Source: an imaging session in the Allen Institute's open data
# Seven pictures quieten a patch of VIP interneurons, and the eighth lets it go

VIP interneurons in visual cortex are known as cells that follow running and arousal and are suppressed by familiar pictures. In the patch of mouse primary visual cortex described here, seven well-learned photographs did hold them down. The eighth, from the same training set, did not. When it came up, the local VIP network rose, on average, most of the way to the level it kept on a blank screen, and became prone to bursts. Of 31 cells, 25 had this picture as their favourite.

Running, by contrast, barely changed the network's average level during the pictures, while raising some cells and lowering others. This was also the first day on which the mouse met gaps in the picture sequence, and the network's response to those gaps nearly tripled as the hour went on.

## The circuit and the experiment

VIP cells, named after the vasoactive intestinal peptide they make, are inhibitory neurons found mainly in the upper cortical layers. Other work has shown that they inhibit somatostatin interneurons, which in turn inhibit pyramidal cells. Active VIP cells therefore tend to lift a brake from the cortex. Somatostatin cells inhibit them back, so the two types form a seesaw. High-contrast gratings tip it towards somatostatin cells, while faint ones can tip it towards VIP cells (Millman et al., 2020, eLife). Only VIP cells were visible here, so every statement below about their partners is an inference.

A 200-day-old male mouse watched a photograph flash for a quarter of a second, every three quarters of a second. After a series of typically 13 repeats the photograph changed, and a lick then earned water. The mouse had seen these eight pictures in 42 earlier sessions. For the first time, some flashes were left out, 187 in all. Five minutes of blank grey screen came before and after the hour of pictures, and ten showings of a 30-second film ended the session.

The mouse worked for only ten minutes, catching 22 of 38 changes. Afterwards it caught 4 of 270 and spent half its time running. Most of what follows describes an awake animal that had stopped doing the task.

Calcium signals were imaged about 11 times a second at four depths, in one column roughly 0.4 mm wide. They yielded 31 distinct cell bodies: 12 at 75 µm, 10 at 150 µm, 7 at 225 µm and 2 at 278 µm. At the three deeper levels the outlines used to read out the signals had slipped off the cells, so those 19 signals were recovered from the area around each outline and are less pure.

The slipped outlines sampled the mesh of VIP dendrites and axons at 150 to 278 µm, which gives a pooled measure of the network, called the fibre signal here. It is given as a percentage of resting brightness, measured from its level under the seven ordinary pictures or from just before an event. The percentages are small because resting brightness includes much background. Single cells are measured in standard deviations (SD) of their own activity.

## One picture releases the network

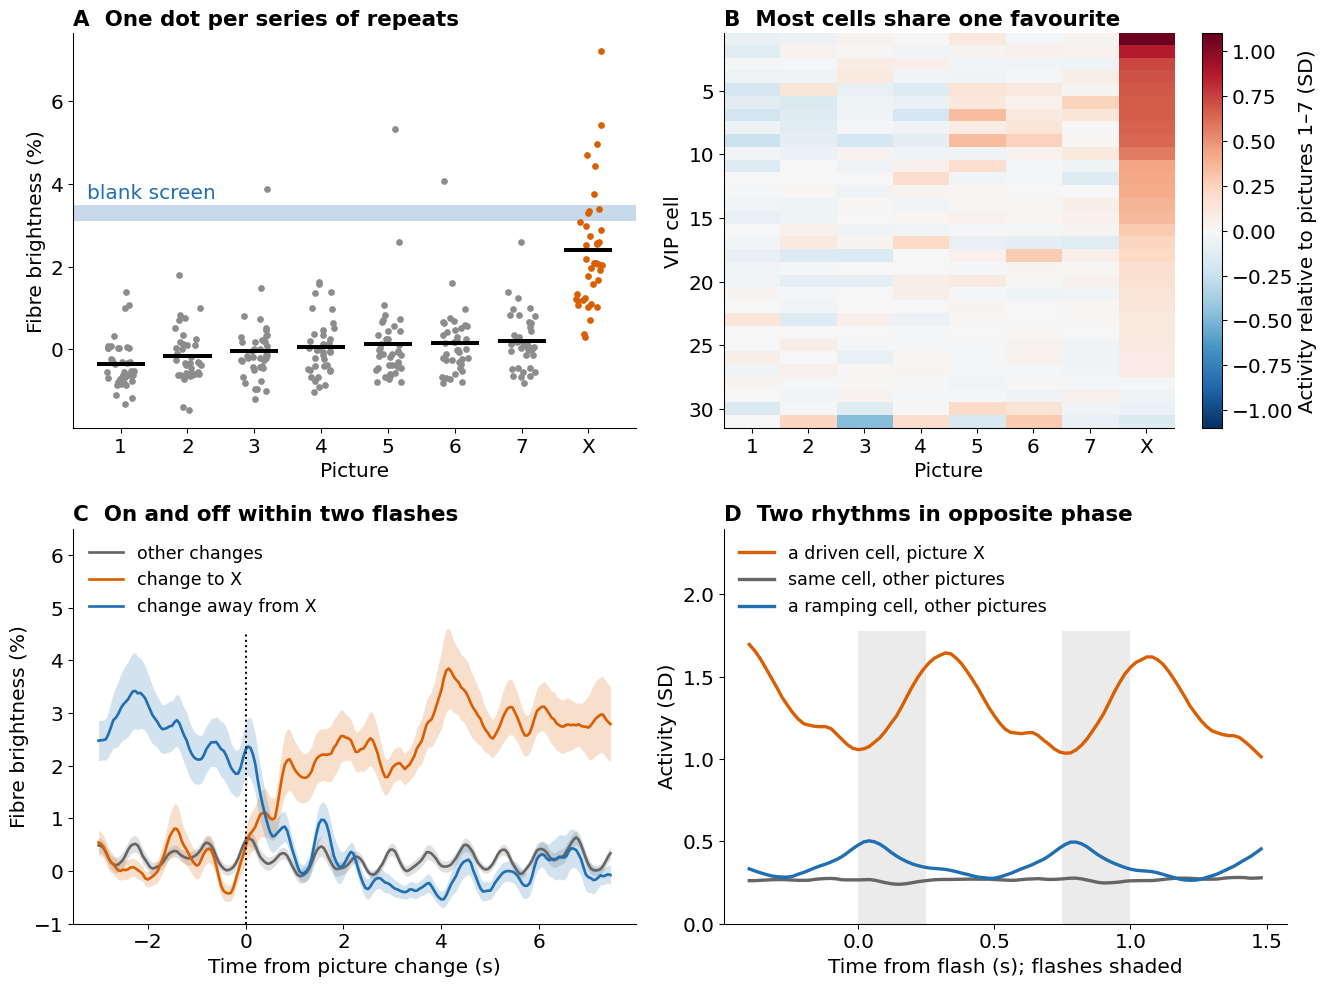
Call the exceptional photograph picture X (im062 in the Allen set). Across its 40 series of repeats, the fibre signal stood 2.4% above its level under the other seven, which all lay within 0.4% of their common mean (panel A). A blank screen typically held it 3.1 to 3.5% above that level. As far as this network was concerned, flashing X was closer to showing nothing than to showing another picture.

The cells agreed with one another (panel B). Twenty-five of 31 were most active under X, where chance would give about four. Twenty-four were significantly raised and none significantly lowered. The rise appeared at all four depths and in 8 of the 12 directly measured shallow cells.

The state followed the picture closely (panel C). After a change to X, the fibres were up by 1.0% during the first flash cycle and 1.9% during the second, and they stayed up for the rest of the series. After a change away from X, they were nearly back down by the second cycle. Changes among the other seven pictures, the very events the mouse was trained to report, moved them by only 0.1 ± 0.1%.

Behaviour does not explain this. The rise was 2.7% in the still mouse and 2.1% in the running mouse. Whether X was showing accounted for 44% of the variation between series, while running and pupil size together accounted for less than 1%. Eye position and brain movement left the effect unchanged. Nor was it stray light from the screen, since it persisted through the grey intervals between flashes.

One explanation is that X has little contrast in the part of the visual field this column sees. It would then fail to recruit the somatostatin cells that hold VIP cells down. This is a guess, because neither the pictures nor the receptive fields were available. It predicts that a column looking elsewhere would have a different exceptional picture, or none. Here, at least, familiarity alone was not enough to keep VIP cells quiet.

## The released network bursts, and some cells are driven

Under X the network was restless. It produced occasional bursts, sudden rises of at least 10% in the fibre signal, that lasted about half a second and typically recruited seven of the 31 cells. Away from omissions, bursts came 1.9 times a minute under X, in about a quarter of its series, and 1.8 times a minute on the blank screen, but only 0.2 times a minute under the other pictures. More than half occurred while the mouse stood still. Brief, regular flashes of an ordinary picture thus prevented about nine in ten bursts.

The cells that gained most from X also tended to gain most from the blank screen nearest in time (rank correlation 0.43 early in the session and 0.47 late). Yet X was more than a blank (panel D). The ordinary pictures, taken together, excited no cell in time with the flash. Nine cells instead climbed during the grey interval and fell when the picture arrived, the pattern known for familiar images (Garrett et al., 2020, eLife). Under X, seven cells rose with each flash and peaked 0.25 to 0.4 seconds after its onset, in roughly the opposite phase.

X therefore seems both to withhold suppression and to supply some excitation. A weak stimulus would do this if it reached VIP cells while staying below the threshold of their somatostatin rivals, as faint gratings are thought to do.

## The response to a missing flash is there early, then grows

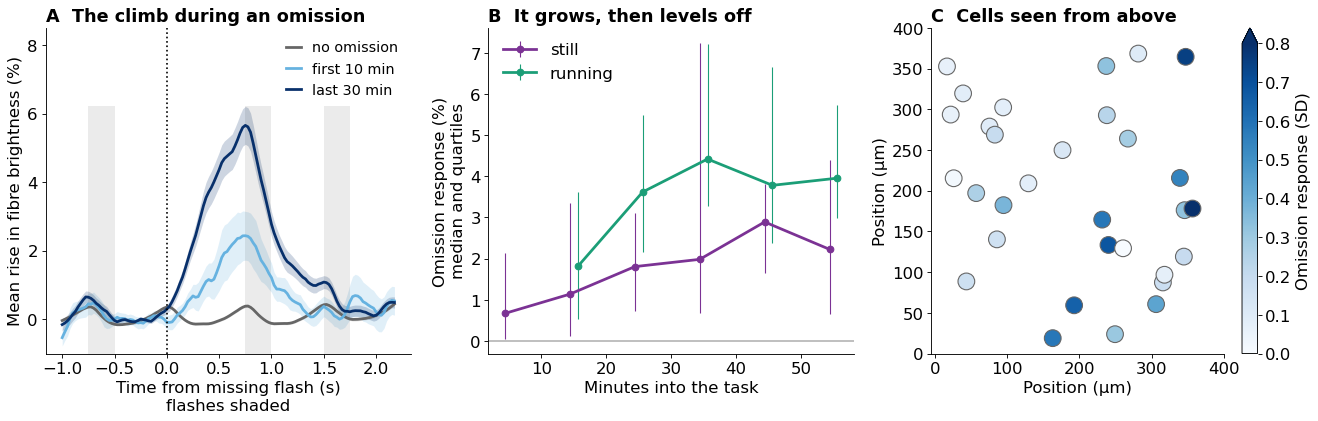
When a flash was left out, 23 of the 31 cells became more active. The fibre signal left its usual course about 0.1 seconds after the flash was due and climbed until the next picture arrived (panel A). Averaged over the whole hour, it peaked at 4.6% and lost half of that within a quarter of a second. This ramp is a standard result, and running speed and pupil size hardly changed while it climbed.

What this session adds is the ramp's early history. The first 11 omissions the mouse ever met already drew a median rise of 1.2%, against zero for ordinary flashes. The response was small, however, and it grew with time. Its median was 1.2% over the first ten minutes and 3.4% over the last thirty, by which time it had levelled off (panel B). Running enlarged it, from 2.1 to 3.6% in the period after the mouse quit, but the growth also occurred in the still mouse, from 0.7 to 2.5%. The pupil widened over the hour, yet the response grew even among omissions met with a narrow pupil. Quitting brought no immediate jump: in the next ten minutes the median was 1.3%.

A simple surprise signal should be largest when omissions are newest, and this one did the reverse. It was also indifferent to how recently the last omission had occurred (rank correlation −0.03). A general gain in signal strength is unlikely, because the effect of X did not grow: it was 2.4% in the first half hour and 2.2% in the second.

The growth need not mean that the circuit learned about omissions. The small ramp between ordinary flashes grew in similar proportion, from 0.25 to 0.66%. One economical reading is that VIP cells rebound whenever a picture's suppression wears off, and that prolonged flashing strengthens the rebound. Disengagement and a slow drift of focus remain rival explanations. Although 26 cells trended upward, only one did so significantly on its own, and that cell was probably drifting into focus.

## The rebound depends on place and on the preceding picture

Cells in one half of the field answered omissions twice as strongly as cells in the other half, 0.41 against 0.20 SD (panel C; rank correlation with position 0.51). The fibres sloped the same way relative to their response to X or to the blank screen, so uneven visibility is an unlikely cause. Flash-locked excitation by X sloped the opposite way. Cells that rose most with each flash of X tended to answer omissions least (rank correlation −0.55), although a cell's overall rise under X did not predict its omission response.

The preceding picture mattered too. Among the seven ordinary pictures, the median omission response ranged from 1.1 to 4.7%. Differences remained after allowing for time and running, though the order of the pictures repeated only loosely between the two halves of the hour. Earlier work found that VIP omission responses carry no information about which picture is missing (discussed by Najafi et al., 2025, iScience). The conflict is only partial. Here the pattern across cells identified the missing picture on just 21% of held-out omissions, against 14% by chance, too small a margin to trust. The picture mainly set how large the shared response was.

Both observations would fit a rebound shaped by the local content of the picture, since neighbouring parts of cortex see neighbouring parts of the screen. The spatial slope was found by inspection in one field and needs repeating.

Moment-to-moment fluctuations had little such layout. With the effects of pictures and behaviour removed, cell pairs correlated at about 0.13 whether they lay less than 100 µm or more than 300 µm apart sideways. Pairs within a plane correlated more than pairs over 100 µm apart in depth, 0.17 against 0.09, but mostly because the deepest, less cleanly measured cells correlated weakly with all others, their own neighbours included. The cells seem to share a weak input that spans the column.

## Running divides the cells

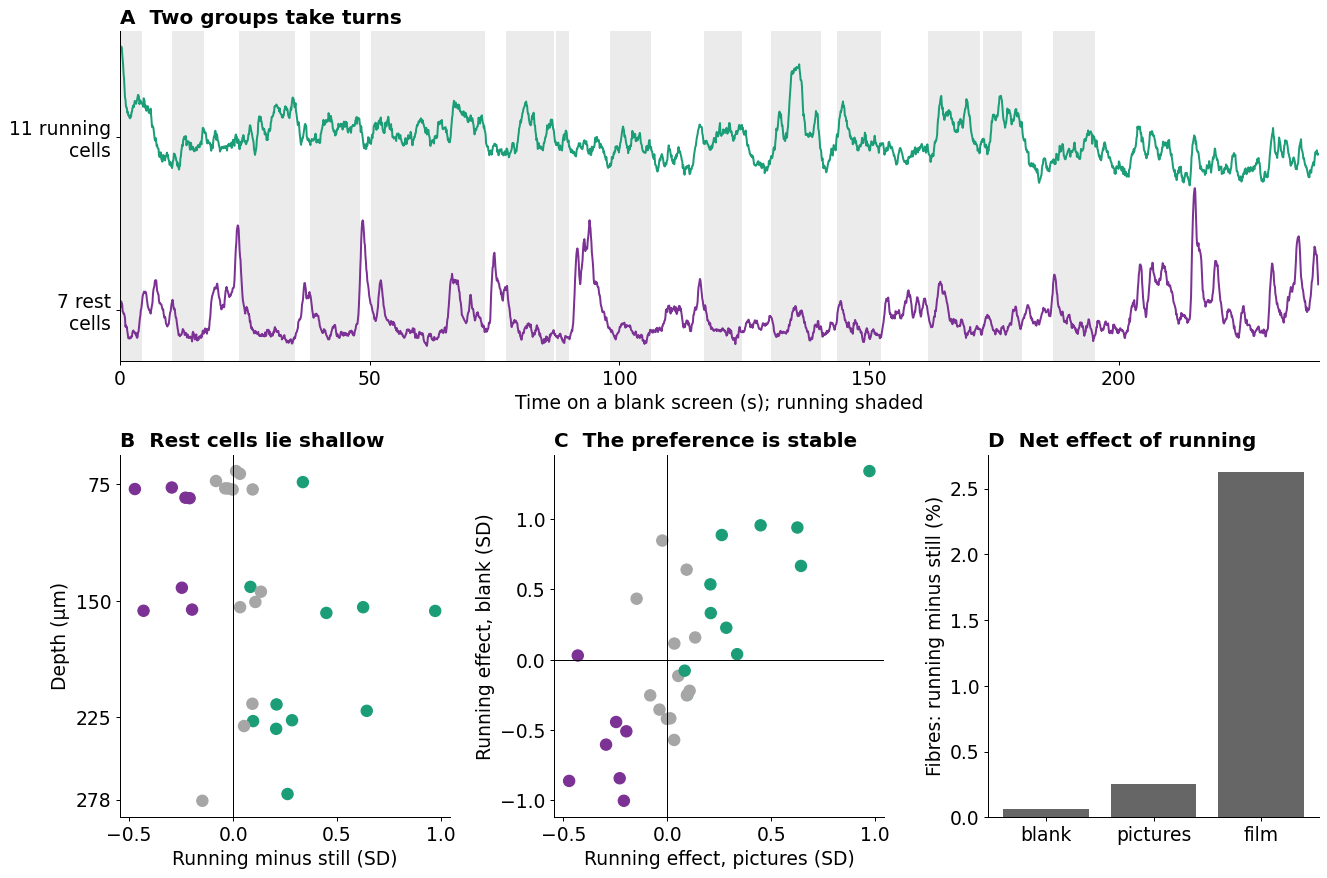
The mouse ran fast, at about 41 cm/s, yet running raised the fibre signal by only 0.25% during the pictures and even less on the blank screen. Single cells, however, fell into two opposed groups. Eleven were significantly more active during running, and seven were more active at rest. Panel A shows their averages, scaled separately, with the rest cells flaring in the pauses between bouts of running.

Each cell's preference was stable. It agreed between the two halves of the hour (rank correlation 0.93) and between pictures and blank screen (0.75; panel C). The rest cells spent 2 to 13 times as much of their time in large calcium transients when the mouse was still as when it ran. On the blank screen they correlated with one another at 0.37, but with the running cells at only 0.08. Running can shift the focus and mimic such an effect, but five of the seven kept their preference when slow changes in brightness were discounted.

All seven rest cells lay at 75 or 150 µm, whereas six of the nine deeper cells preferred running (panel B). With so few deep cells this could be chance, but it recalls a finding from gene expression: most VIP cells in visual cortex prefer running, but a reelin-expressing type, thought to belong to layer 1, does the opposite (Bugeon et al., 2022, Nature). Some rest cells may be of that type, although nothing here identifies them and three lay at 150 µm, below layer 1. Both groups rose under X, so the visual control cut across the division by behaviour.

The balance also depended on the screen. During the later showings of the film, running raised the fibre signal by 2.6%, about ten times its effect during the pictures (panel D). Leaving out the second showing and the largest burst still gave 1.8%. The rest cells largely lost their preference then. Moving images may supply an excitation that running amplifies, but this rests on under five minutes of film.

## When the pictures stop, the network overshoots

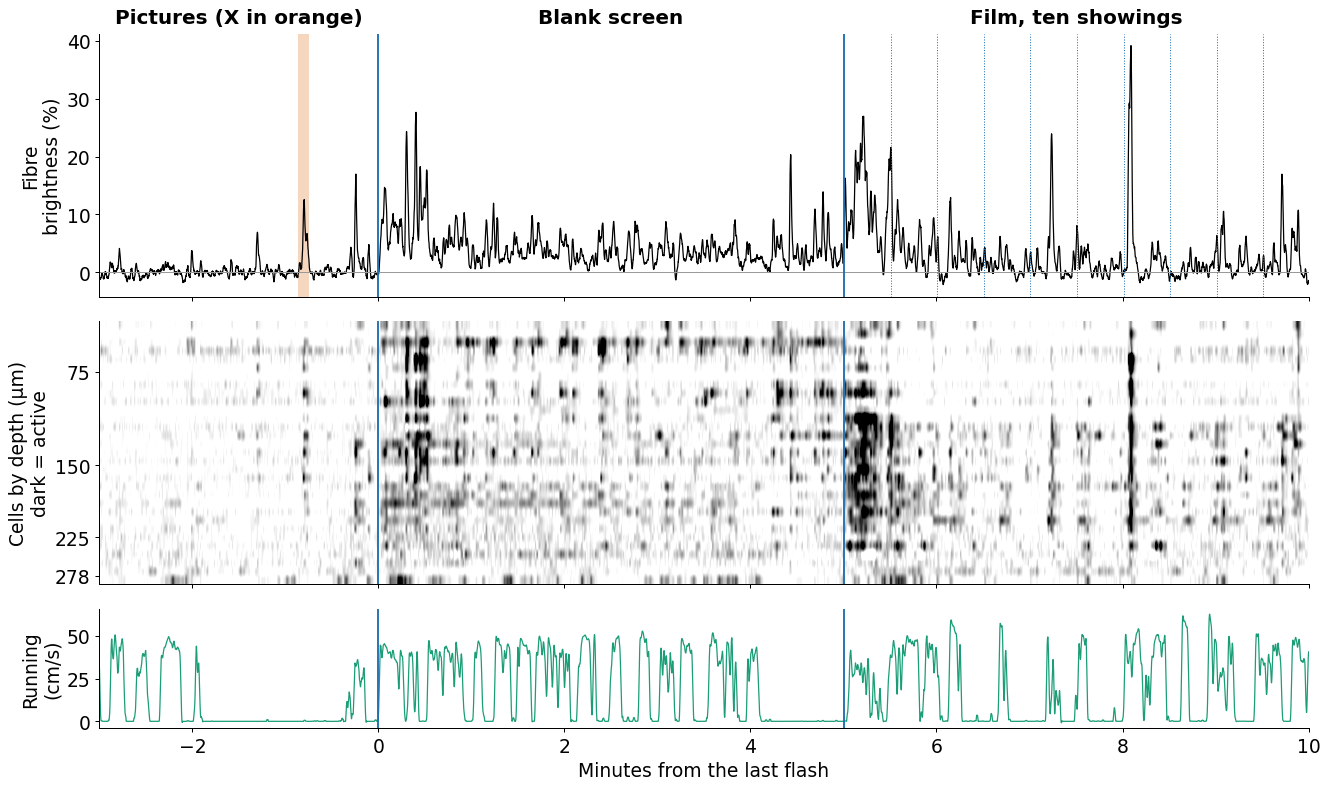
The end of the picture sequence was in effect an omission that never ended. The fibre signal kept climbing well past the time of the next expected flash and stood at 11.6% between two and five seconds after the last picture. It averaged 7.3% over the first minute, helped by a cluster of large bursts, and 4.0% over the second, then settled at 3.5%. Twenty-nine of the 31 cells were brighter on the blank screen than in the preceding minutes of ordinary pictures.

The mouse happened to start running as the pictures ended, which clouds the first seconds. But it ran equally fast in the first and second minutes, while the signal nearly halved.

An ordinary omission may therefore reveal only the start of a larger release. The overshoot is what one would expect if the circuit had adapted to an hour of suppression and needed about a minute to readjust. The same adaptation could explain the growing omission response. That link is a hypothesis, because the transition occurred only once and the network can also wind down without preceding pictures. On the opening blank screen it sank more slowly, from 4.3% in the first minute to 1.7% in the fifth.

## The film excites the network mainly the first time

The strongest half-minute of the whole session came with the first showing of the film. The fibre signal averaged 11.7%, then 4.5% on the second showing and 2.0% over the remaining eight, below its blank-screen level. Twenty-three of the 31 cells were most active during the first showing.

General arousal does not seem to account for this. The mouse did start running as the film began, after nearly a minute of stillness, but similar starts during the pictures brought half-minute averages of at most 3.4%. It also ran nearly twice as fast during the second showing as during the first, 36 against 19 cm/s, with an equally wide pupil. Nor had the cells lost the ability to respond, since a large burst interrupted the seventh showing. About half of the cells continued to follow the film's content repeatably, though mostly weakly.

Novel pictures are known to drive VIP cells where familiar ones suppress them (Garrett et al., 2020). The film may show a similar switch, largely complete after one or two viewings. Whether the mouse had seen this film on an earlier day is unknown, so the trigger may have been the abrupt change of scene rather than true novelty.

## What this patch of cortex suggests

In this one mouse, VIP cells behaved like a network that is active and prone to bursts by default, and that ordinary familiar pictures keep pressing down. A missing flash, one particular picture and the end of the sequence each released it, for about a second, for a series of repeats and for minutes respectively. During the pictures, running mainly decided which cells were active and enlarged the response to a missing flash.

If X is indeed faint here, and if these cells disinhibit pyramidal neurons as they do elsewhere, this column would raise its gain when its own part of the scene offers little, and briefly when the scene changes in kind. Recording somatostatin cells in such a column, with a map of what it sees, would test that idea: they should answer seven of the pictures and fall quiet for the eighth.

